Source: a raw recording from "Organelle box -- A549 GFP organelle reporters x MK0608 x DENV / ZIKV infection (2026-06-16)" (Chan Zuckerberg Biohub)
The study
Live human A549 lung adenocarcinoma cells carrying a GFP organelle marker and an mCherry virus reporter are filmed with or without dengue or Zika virus, in DMSO or MK-0608, a chemical inhibitor of viral genome replication.

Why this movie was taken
It is one of 16 fields of the dengue plus 30 uM MK-0608 condition with this marker; companion wells hold uninfected cells with DMSO or drug, and dengue with DMSO. Nobody chose it for its content. Top left: GFP-TOMM20 (mitochondrial outer membrane), maximum projection that may miss part of the cells' depth. Top right: label-free phase, one plane. Bottom left: mCherry pAL40, a dengue infection sensor; from general knowledge, not the record, such sensors sit on the endoplasmic reticulum and enter the nucleus once cut by viral protease. Bottom right: merge, GFP green, mCherry magenta. Spinning-disk confocal, 0.353 µm per pixel, gamma 0.7, bright parts may saturate. Four frames at 0, 6, 12 and 18 h after the first; filming began a few hours after virus addition, exact delay and dose not given. Cells may move, divide or detach between frames. No bleaching, drift or focus correction.

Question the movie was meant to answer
With virus and drug both present, where is the sensor signal in each cell over 18 h, and do mitochondria or cell shape and number change?

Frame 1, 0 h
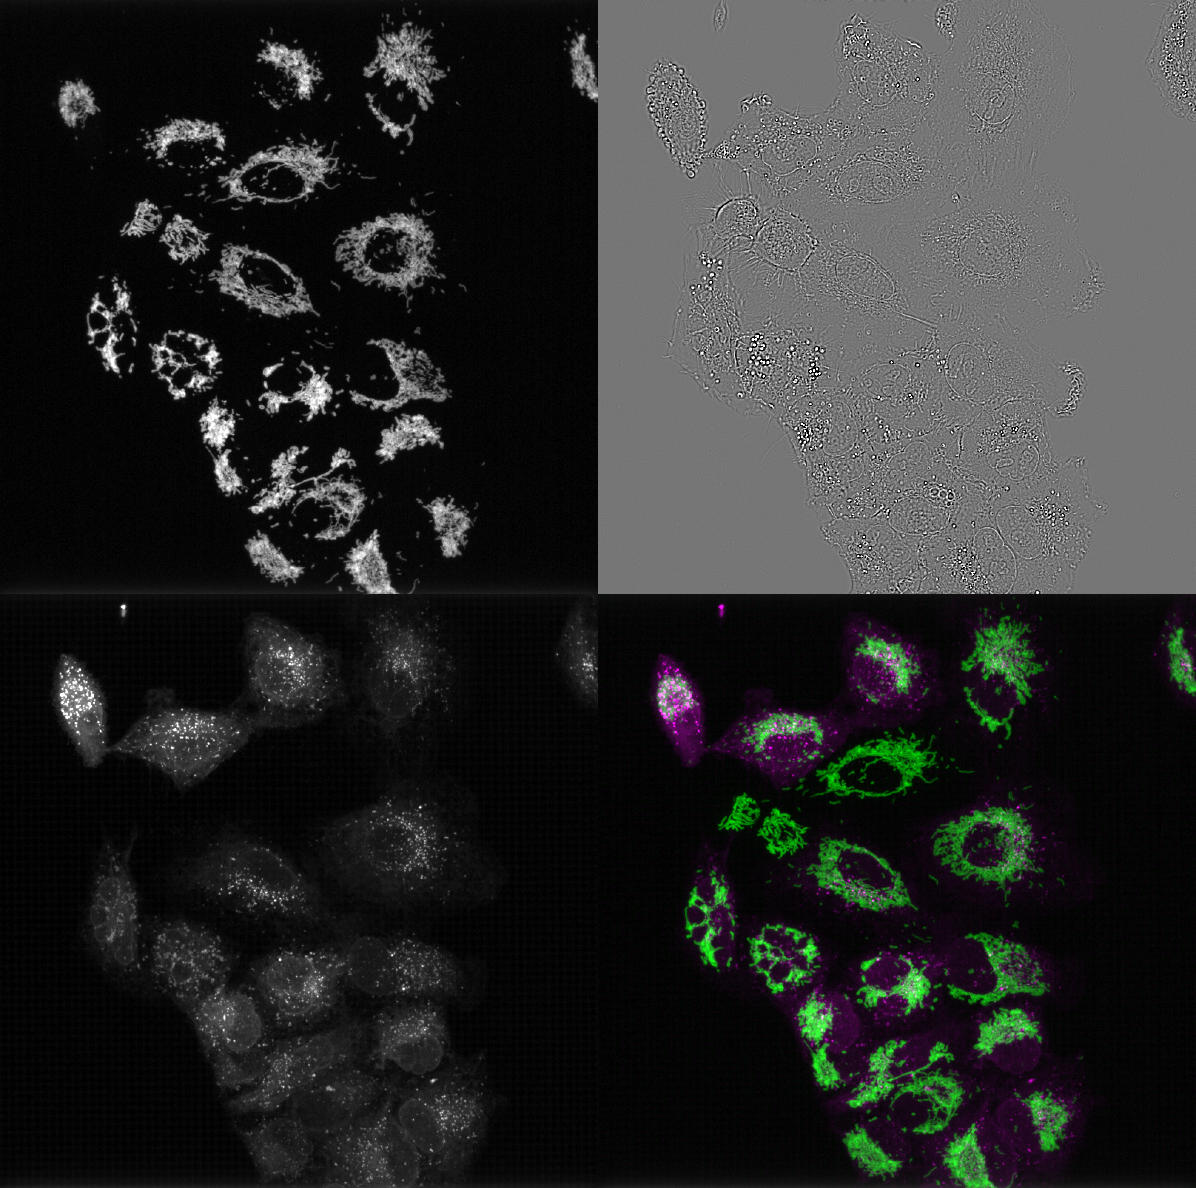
These A549 lung carcinoma cells carry two reporters: TOMM20 on the mitochondrial outer membrane, and a sensor that probably sits on the ER until dengue's NS2B-NS3 protease cuts it and frees mCherry to enter the nucleus, as a similar reporter does (PMC9640912). Dengue normally translates its incoming RNA into a polyprotein, then copies that RNA on remodelled ER, so protease accumulates as genomes multiply. MK-0608, whose triphosphate inhibits the viral polymerase (PMC4862633), should stop that amplification, leaving only the little protease made from input genomes. The test is whether nuclei stay unfilled.

A little over twenty cells form a loose island, mostly spread and attached. Most mitochondria form filamentous networks around or to one side of the nucleus. In two neighbouring cells they weave around rounded gaps up to about 7 µm wide. These are probably lobes of a multilobed nucleus: in the slimmer cell the sensor outlines several gaps with a nuclear-envelope-like rim, and the refractile bodies seen in phase, about 2 µm across, are too small to fill them. Two small, rounded cells side by side look like recent daughters.

Sensor level varies widely: one slender cell is very bright, while the daughter pair and an elongated neighbour have almost none and cannot report infection. Elsewhere it is diffuse with perinuclear puncta, possibly lysosomal mCherry. Several cells low in the island show smooth, modest nuclear signal. Uninfected cells, with or without drug, show similar faint nuclei and puncta, so this is probably baseline rather than early cleavage.

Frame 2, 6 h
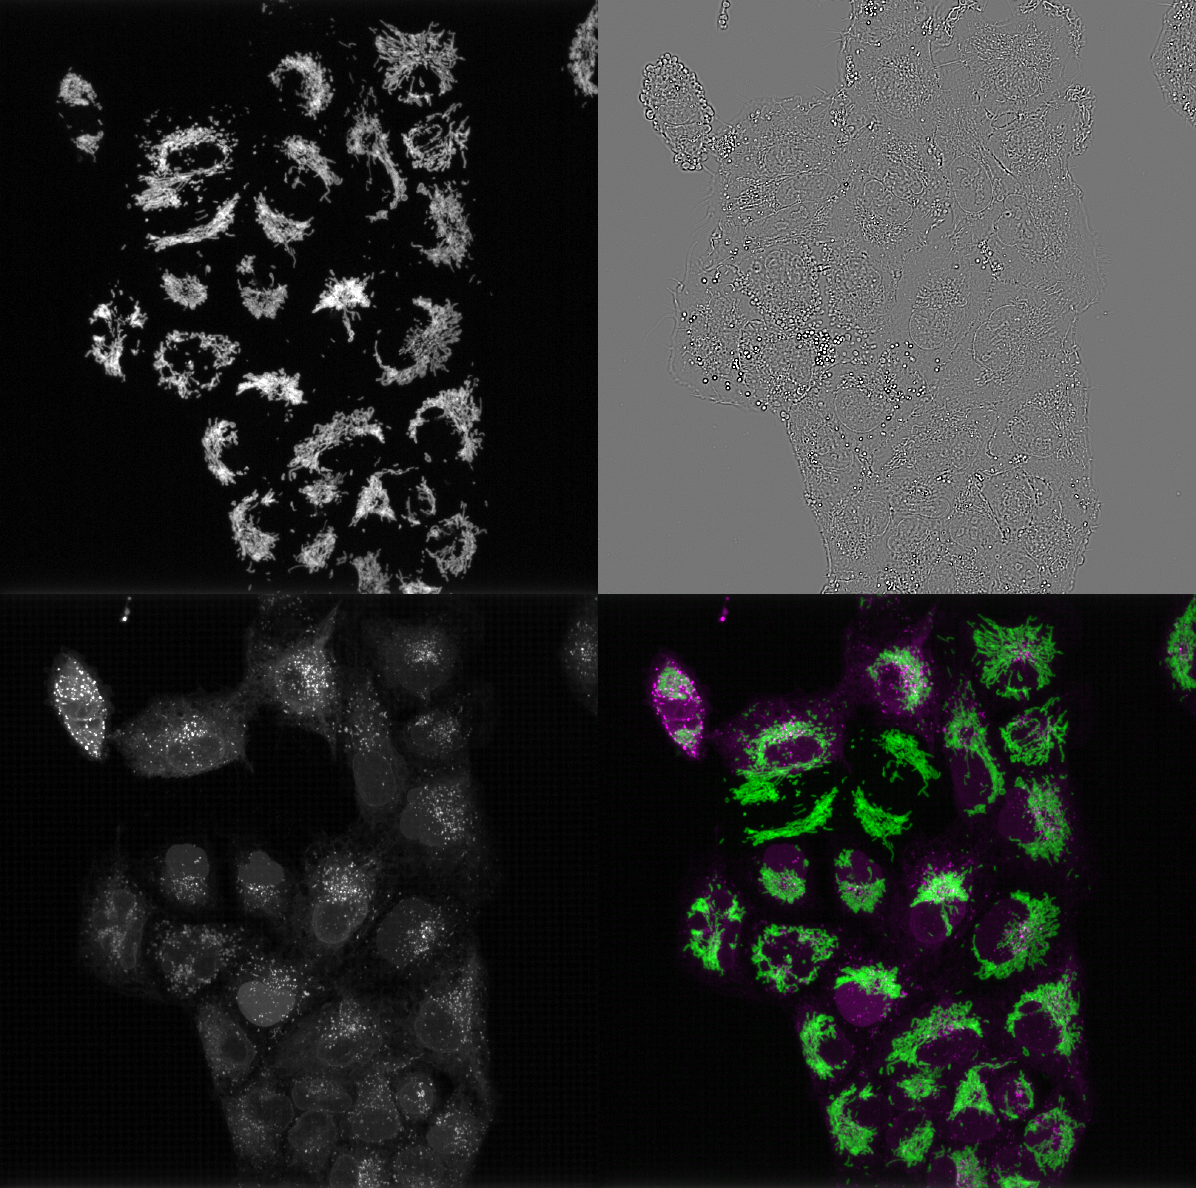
The island has grown more crowded, from a little over twenty to about thirty-two cells. Division probably contributes, although migration could too. Four neighbouring cells now lack sensor where there were three, so the elongated one may have divided while the small pair spread. The very bright cell has probably divided as well: a line crosses it between two abutting nuclei, and its mitochondria now form one cluster at each end, as expected if each daughter inherited a share.

A few cells now show smooth nuclear mCherry above their cytoplasm, clearest in one cell beside the lobed pair and modest in two small, matched cells above it. Those two may be daughters of the spread cell that occupied that area. Residual replication or protease translated from input RNA could explain this cleavage, but mitosis, which opens the nuclear envelope, could also admit free mCherry. Most other cells keep puncta and weak nuclear signal, like uninfected cells, so replication is not shown to have escaped the drug. In an infected field without drug, more nuclei have already begun to fill by this time.

Mitochondria remain filamentous, often gathered to one side of the nucleus. In one of the two lobed cells they now ring the nucleus more than thread through it, probably because the lobes have shifted, while refractile bodies now spread across neighbouring cells.

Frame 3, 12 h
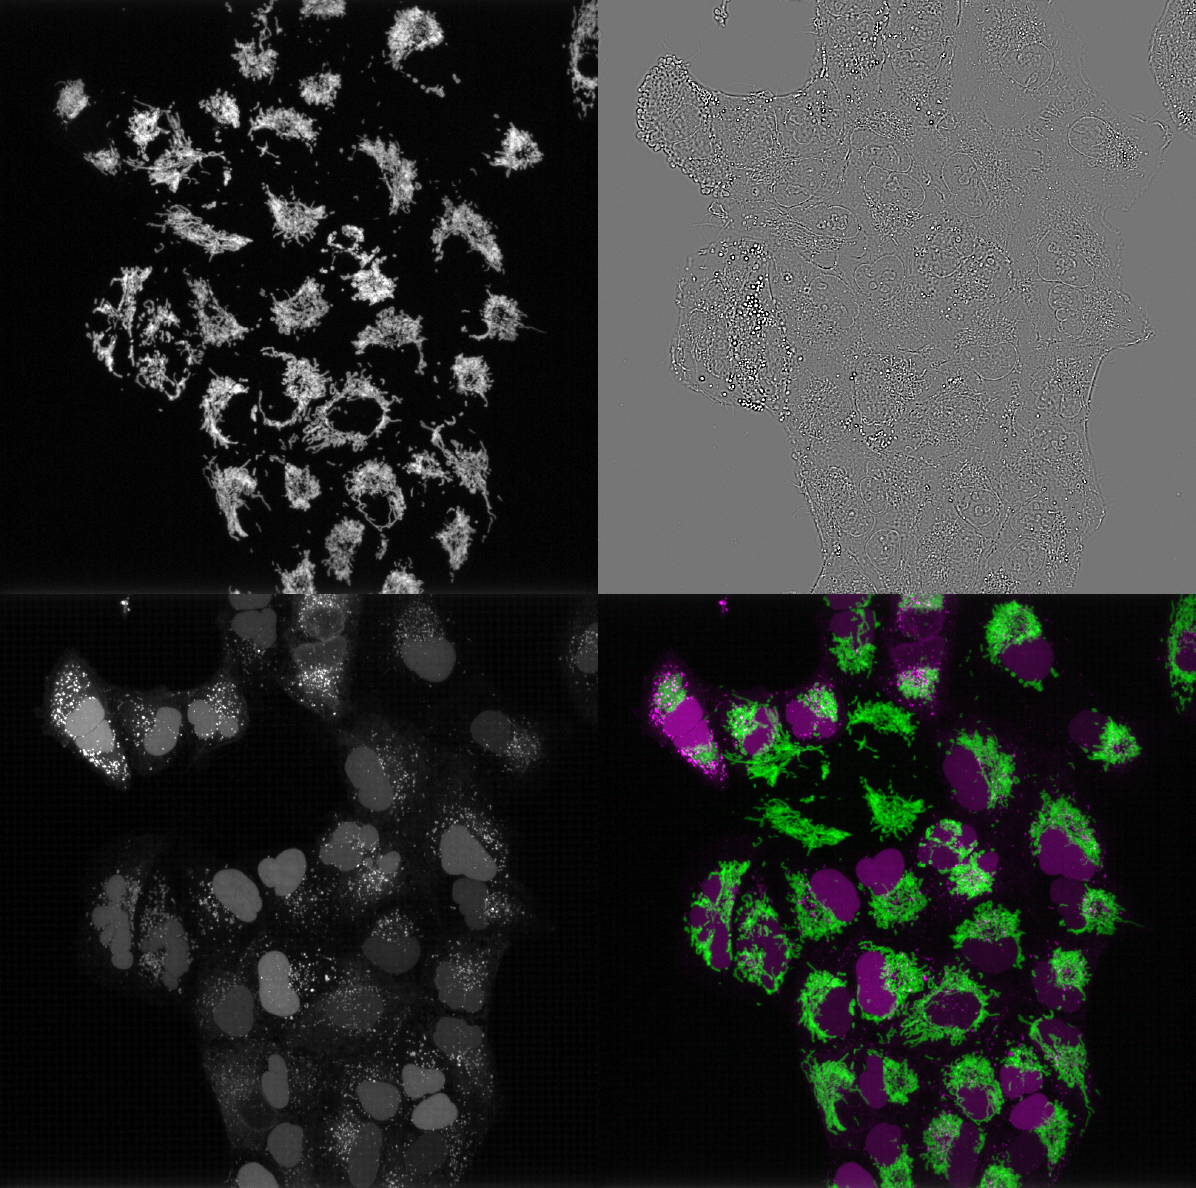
Protease cleavage of the sensor has probably become general. Most sensor-positive cells now have a smooth, filled nucleus, while the diffuse ER-like signal has faded around it and puncta remain. Mitotic leakage can no longer be the main explanation, because the shift reaches most of the island in 6 h, far more cells than appear to have divided. Leakage caused by the drug alone is also unlikely, since uninfected cells in MK-0608 keep unfilled nuclei at this time. Viral replication despite MK-0608 is the simplest reading, though input-RNA translation remains possible. The drug may still be slowing infection: filling is more complete in an infected field without drug and much less complete in another drug-treated field of this well.

Some cells lag. Two abutting nuclei at the upper edge still show rims within bright cytoplasm, and one cell low on the island's left side keeps cytoplasmic sensor around a darker nucleus. The sensor-negative group stays uninformative.

Mitochondria remain filamentous, often packed against one side of the nucleus; several nuclei are indented or lobed. Similar notched and lobed nuclei, with organelles in the hollow, occur in uninfected cells, so infection is not needed to explain the shape; nuclear mCherry simply makes it plain. In the lobed pair, mCherry now fills lobes like those the mitochondria wove around earlier. The bright cell's two mitochondrial clusters flank two abutting nuclei, consistent with a daughter pair. One large upper-left cell has probably divided. The island has grown to nearly forty cells, some newly in view at its edges, without widespread detachment.

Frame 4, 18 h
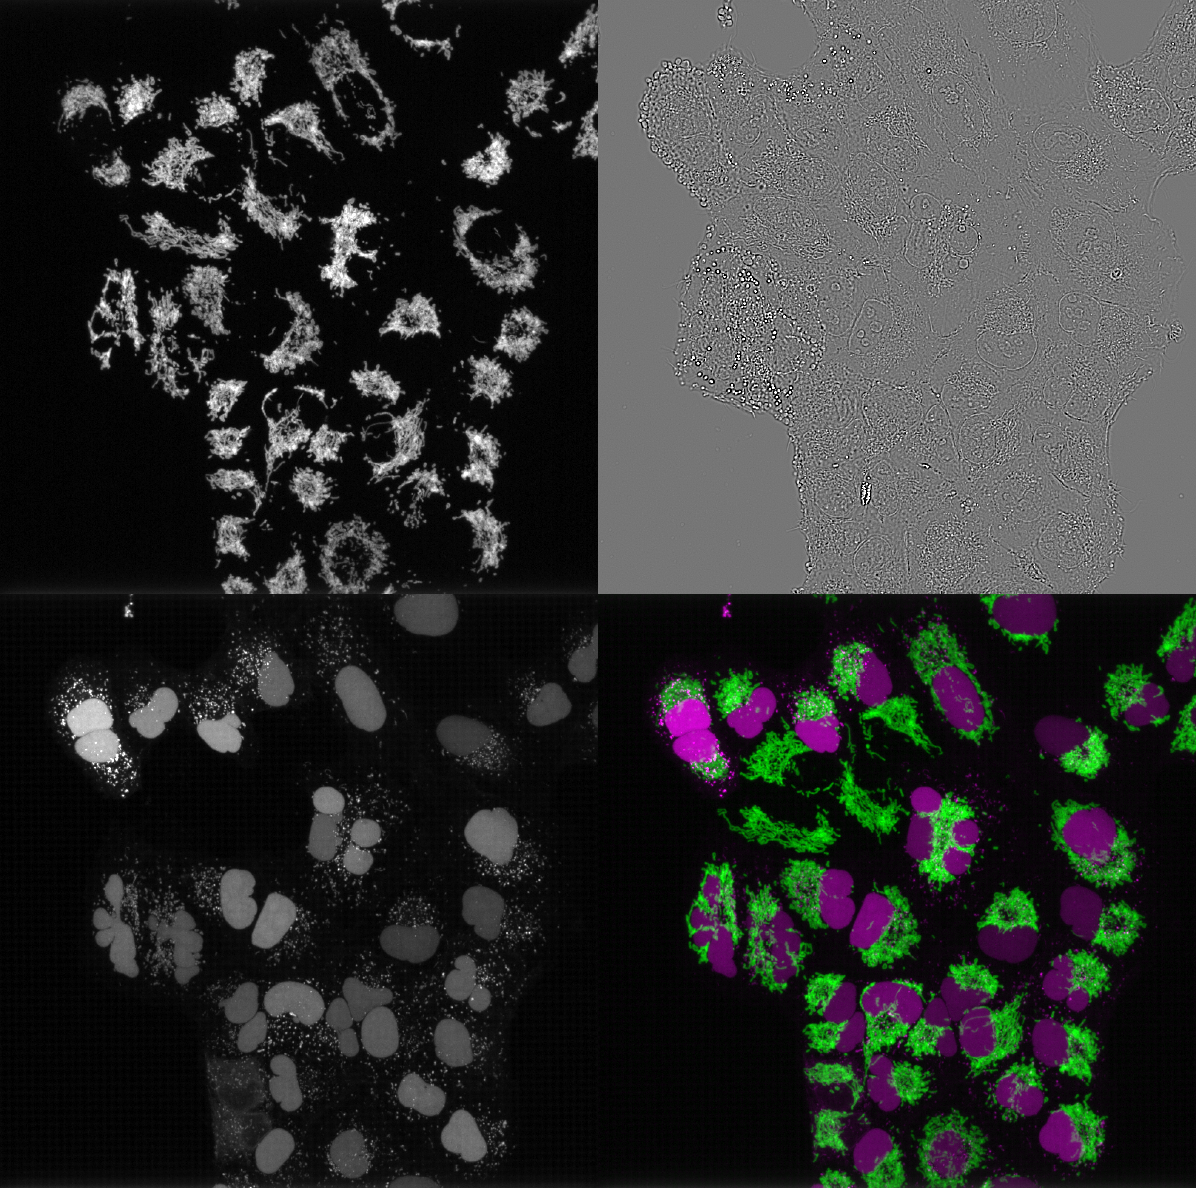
Cleavage of the sensor now looks close to complete in most reporting cells: their nuclei have generally filled further, little diffuse ER-like signal remains and the puncta persist. This sustained accumulation fits continuing protease activity, so MK-0608 has not kept the sensor out of nuclei here. Drug-related leakage does not explain it, because uninfected cells in the same drug still have unfilled nuclei at 18 h. Incomplete inhibition or translation of input RNA remains. Another drug-treated field of this well still holds many unfilled cells, so this island may be more heavily infected than its well overall.

Two neighbouring cells low on the island's left side are useful exceptions: they keep diffuse cytoplasmic sensor, with nuclei no brighter than the cytoplasm and several-fold dimmer than filled neighbours, probably because they are uninfected or controlled. Where only one such cell was clear at 12 h, a division probably made two, which would further weaken mitotic leakage.

Just above them, one cell has apparently become a matched pair, so infected-looking cells probably still divide. The very bright pair keeps two abutting nuclei, both brighter than before. A central cluster has several nuclear bodies around one mitochondrial mass, perhaps severe lobing or failed cytokinesis. Mitochondria stay filamentous, the island holds about forty cells, little changed since 12 h, and no widespread detachment appears.

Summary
Dengue's protease should cut the ER-anchored sensor and free mCherry to enter the nucleus, while MK-0608, by stopping genome copying, should limit how much protease accumulates. At 0 h a little over twenty A549 cells carried mostly diffuse and punctate cytoplasmic sensor, with modest nuclear signal in a few that resembled the baseline of uninfected cells. By 6 h there were about thirty-two cells, and a few nuclei had begun to fill. By 12 h most reporting cells had a filled nucleus and had lost most of their diffuse cytoplasmic sensor, so the change was steepest between 6 and 12 h: strongly filled nuclei rose from about 1 to 21, then to 32 by 18 h. Two clear holdouts remained. The puncta persisted throughout and also occur in uninfected cells, so that mCherry pool, possibly lysosomal, seems inaccessible to cleavage. Cell number rose to nearly forty by 12 h, probably through division with some migration, and then changed little. Mitochondria stayed filamentous, often in compact masses beside nuclei that were indented or lobed.

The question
The sensor moves from cytoplasm to nucleus in most reporting cells, in a few at 6 h, generally at 12 h and most strongly at 18 h. Two neighbouring cells keep cytoplasmic sensor and unfilled nuclei at 18 h; four sensor-negative cells cannot report. Mitochondria often sit beside nuclei without widespread fragmentation, as in uninfected cells; cell number rises, and no widespread detachment or rounding appears. The movie answers this descriptive question clearly for most cells. Two uninfected fields in MK-0608 showed no strongly filled nucleus at any time, which argues against drug-related leakage. An infected field without drug had already filled most nuclei by 12 h, while a second drug-treated field of this well had filled only a few by then and still held many unfilled cells at 18 h. MK-0608 therefore probably delays or reduces infection without blocking it, but so few fields cannot measure its effect. The sensor reports protease, not RNA replication or virus release, so partial inhibition and input-RNA translation remain unseparated.

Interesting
Nuclei are notched, lobed or apparently multiple by 12–18 h, often with mitochondria in the concavity. Uninfected cells with or without drug also have such nuclei, so much of this probably belongs to these A549 cells and becomes obvious once mCherry fills the nucleus. Whether dengue's juxtanuclear membranes exaggerate it, or failed cytokinesis explains some, is open. A DNA dye with lamin staining, compared between infected and uninfected wells, would test this.

Two adjacent holdouts at 18 h, probably from one at 12 h, may share an uninfected or virus-controlling state. The exception is clear, the lineage only moderately so. Faster imaging plus viral RNA FISH and interferon-response staining would separate these possibilities.

Two neighbouring cells have mitochondria woven around rounded gaps at 0 h, which are probably nuclear lobes: the sensor rims several early, and mCherry later fills lobes of similar size. Their lobing was present before any nucleus filled strongly, so the later cleavage cannot have caused it. They also keep abundant refractile bodies, far smaller than the gaps and perhaps lipid droplets; a neutral-lipid dye and an endolysosomal marker would identify them.

